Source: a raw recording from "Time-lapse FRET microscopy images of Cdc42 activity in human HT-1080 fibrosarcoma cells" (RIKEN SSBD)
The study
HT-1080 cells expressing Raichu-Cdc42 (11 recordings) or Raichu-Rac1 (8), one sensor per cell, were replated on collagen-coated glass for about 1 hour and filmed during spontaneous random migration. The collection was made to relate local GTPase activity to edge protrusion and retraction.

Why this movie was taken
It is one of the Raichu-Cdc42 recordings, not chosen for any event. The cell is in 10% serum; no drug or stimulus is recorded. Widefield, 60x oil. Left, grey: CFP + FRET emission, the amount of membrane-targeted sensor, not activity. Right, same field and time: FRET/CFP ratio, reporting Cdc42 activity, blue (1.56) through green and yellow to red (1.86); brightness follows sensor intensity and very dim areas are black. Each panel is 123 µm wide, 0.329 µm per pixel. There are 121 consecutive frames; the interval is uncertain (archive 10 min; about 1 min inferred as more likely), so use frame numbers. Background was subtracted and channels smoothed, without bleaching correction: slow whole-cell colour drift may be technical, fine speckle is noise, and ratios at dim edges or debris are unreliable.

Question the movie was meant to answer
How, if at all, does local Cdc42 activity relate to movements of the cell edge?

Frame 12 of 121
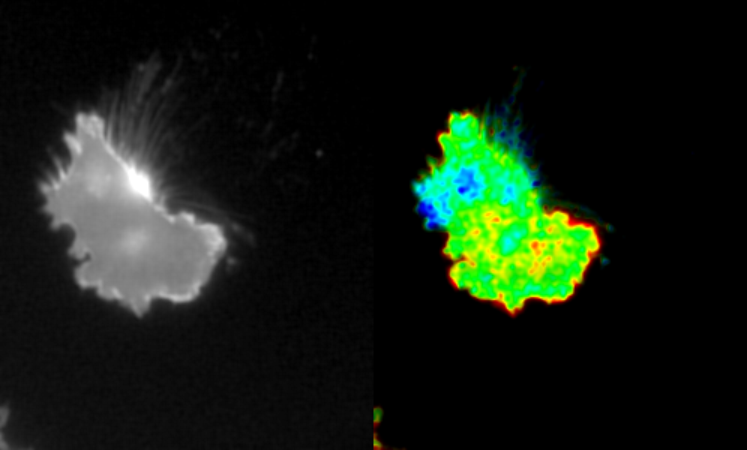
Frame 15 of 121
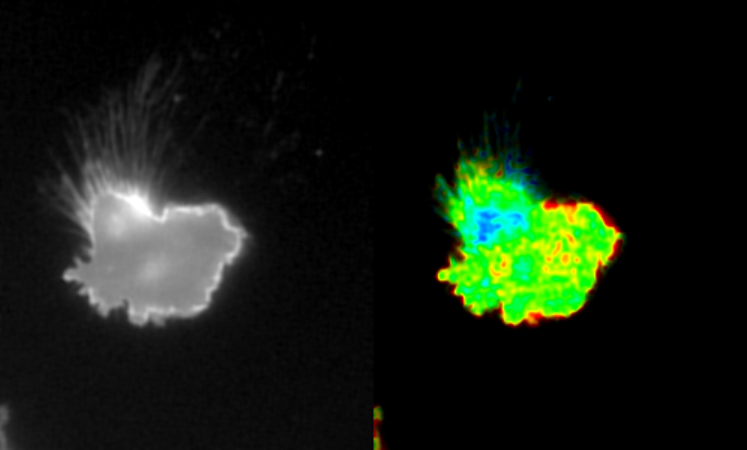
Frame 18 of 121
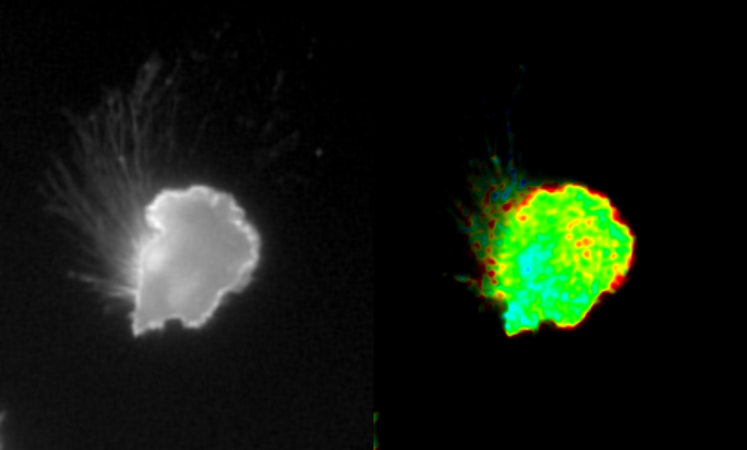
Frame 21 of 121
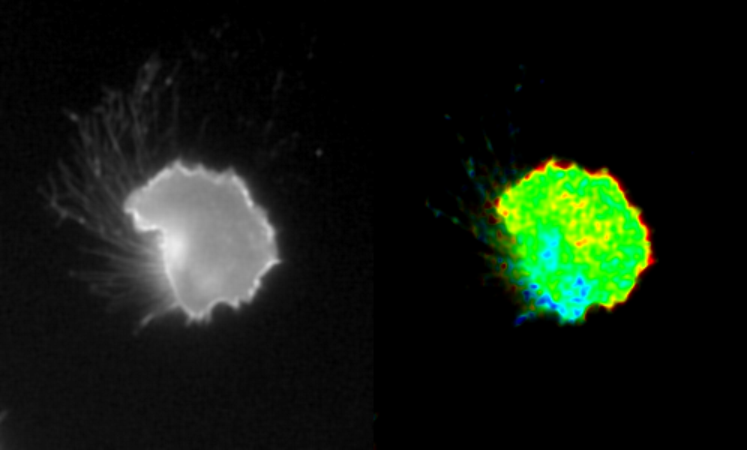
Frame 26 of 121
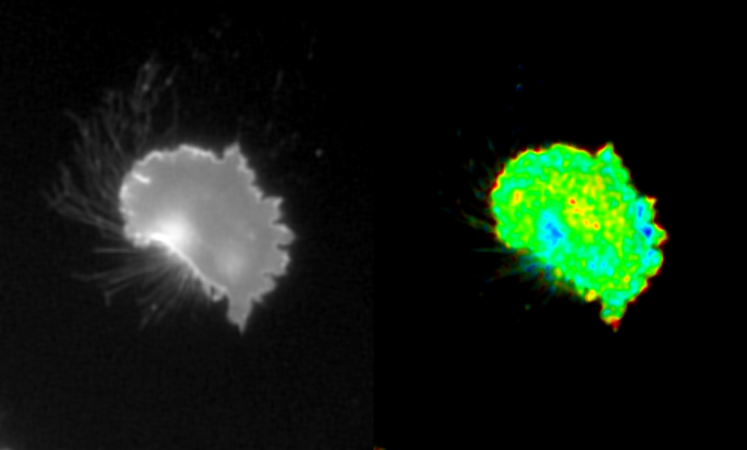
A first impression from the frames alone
Asymmetric timing: Cdc42 loss precedes edge release, while Cdc42 gain mostly accompanies protrusion. Several lobes turn low while still fully extended and only later snap back, leaving fibres. Activity drops at 13 before the recoil by 15, at 16 before 18, and at 84 before 85-86; the 53 recoil follows about six low frames. The summary counts 24 of 32 sudden releases starting from a lowest-quarter rim, whereas edges starting to move brighten on average only as movement begins. The variable wait suggests two steps: loss of Cdc42 support makes an edge releasable, then adhesion failure under tension sets the moment (inference). Low edges that recover (86-91, 101-108) show the first step is reversible. Thinning could itself lower the ratio, and no perturbation was made.

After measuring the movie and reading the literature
Low Cdc42 mostly marks edges already pulling back
In a crawling cancer cell 42 of 53 sudden edge losses came from low-Cdc42 rim, but nearly all of those edges were already creeping back, and across four cells a fall in Cdc42 raised the chance of a later retreat modestly without predicting the sudden snap.

Tests that would show cause, namely adhesion imaging and local Cdc42 inhibition, could not be run, and only four of eleven Cdc42 cells were available.

The cell extends lobes, lets them creep back, then loses whole corners in one frame, leaving retraction fibres. The first reader saw that these corners tend to have low Cdc42 beforehand. That is real: 42 of 53 losses came from the lowest quarter of the rim, with the same tendency in three sister cells.

The stronger claim was that Cdc42 falls while the edge is still fully extended. For most events it does not hold. At 92% of release sites the edge had already retreated over 1 µm in three frames (43 of 51 with looser outlines). The upper end that snaps at 53 shows no preceding drop. Two named cases look as described: the horn before 113, and the lower lobe before 86, which also dims. By a fixed rule, 12 of 43 testable main-movie events show a fall with a steady outline, 10 also with steady brightness, against 5 of 69 in the other cells.

Does a fall warn of anything? Yes, but modestly. On still, brightness-stable edges in four cells, a fall raised later retreat by 10 percentage points after adjustment, and did not raise sudden loss when pooled; in the main cell alone the sudden-loss effect was borderline. A rise raised later advance by 14 points. Tested by level instead, high Cdc42 predicts protrusion more strongly than low Cdc42 predicts retraction. The claimed asymmetry, loss leading and gain only accompanying, is therefore not supported, although the average main-movie curves do look that way. Motion and shape alone predict release nearly as well as with ratio added, AUC 0.875 against 0.881, yet the ratio coefficient survives in the main cell and cell08.

A low edge is not committed. In the main cell, non-retreating low edges lost over 3 µm within five frames 26% of the time and advanced over 1 µm 31% of the time.

PMC4669460, on this cell line and sensor, reports that retraction precedes inactivation and that activity history predicts displacement; PMC2573959 reports the same order earlier. My correlations agree, ratio peaking one or two frames after motion. What is left is an event-level detail: Cdc42 decline goes with, and slightly ahead of, the turn to retreat, while the snap appears to be timed by something else. That last step is inference. Smoothing and rim averaging may blur timing but do not create lobe-wide changes.

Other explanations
1) Two steps: Cdc42 loss makes an edge releasable, adhesion failure sets the moment. For: 10 of 43 main-movie events with a clean fall, horn 103-113, pooled fall-then-retreat effect, residual main and cell08 coefficients. Against: no pooled effect on sudden release, clean falls in only 5 of 69 testable events in the other movies, most releasing edges already moving, no adhesion marker or perturbation. About 15%.
2) Thinning or dimming lowers the ratio or marks release by itself. For: intensity falls before release in most named patches, and intensity carries the prediction in cell07 and cell11 (-1.61, -1.28). Against: adds nothing in main, opposite sign in cell08, horn's ratio dropped before its intensity, fall test requires stable brightness. About 10% as the main cause.
3) Technical: sequential CFP/FRET exposure, smoothing before division, dim-edge division, colour-coded movie read back to ratio, or my rim averaging. Smoothing and averaging could blur timing by a fraction of the band but not create whole-lobe colour changes; the 2-7 µm deep band gives the same result. Comparisons are within-frame, so bleaching drift cannot produce them. Time averaging over a frame could hide sub-frame leads. About 5%.

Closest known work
Nearest: PMC4669460 (opened, passages), same cells and sensor: edge motion precedes Cdc42 change in both directions, and activity history predicts displacement. Left as new: only the event count (low ratio at 42/53 releases) and the finding that a fall precedes ordinary retreat but not the snap.
PMC2573959 (opened, passages): HT1080, Raichu sensors, 1-min frames; morphological change precedes Rac1 or Cdc42 activity by 6-8 min. No sudden-release analysis in the passages read.
PMC8942371 (opened, passages): Rac1, RhoA and traction aligned to protrusion and retraction onsets; RhoA high and traction falling before retraction; Cdc42 stated as not analysed.
PMC4766498 (opened, passages): induced protrusion/retraction with Cdc42, Rac1, RhoA sensors; no spontaneous tail release in the passages read.
PMC10881163 (opened, passages): high Cdc42 in the retracting rear of keratinocytes, so low Cdc42 is not a general condition.
PMC4010534 (opened, passages): Cdc42 cross-correlated with edge velocity in MEFs.
PMC8418531 (abstract only): ratio artefacts at dim edges.

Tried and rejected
Tests that could not be run come first: Rac1 cells, the other 7 Cdc42 cells, an adhesion marker and local Cdc42 inhibition were unavailable, and the clean-fall event count has no pseudo-event control.
Mean of rim ranks (24/53 low) replaced by window-matched rank (42/53), because averaging ranks pulls towards the middle. Two scripts failed on library errors and were rerun. Intensity-only AUC of 0.21 in cell08 is a cross-validation sign flip, not interpreted. Matched-control tests gave mixed isolated p-values: cell11 0.007 without and 0.11 with intensity; cell08 0.23 and 0.0096; cell07 with intensity went the other way (8/28 lower). Stillness and distance thresholds varied in a check (printout cut off at the end): individual retraction intervals shown all include zero; protrusion intervals are clear of zero in 4 of 4 movies in the last frame but not always one or two frames earlier. An earlier draft said ratio gives no warning of retraction; the prospective fall test contradicted that and it was withdrawn. That test used one set of cut-offs chosen afterwards. Rim points are correlated; intervals are 5-frame block bootstraps.

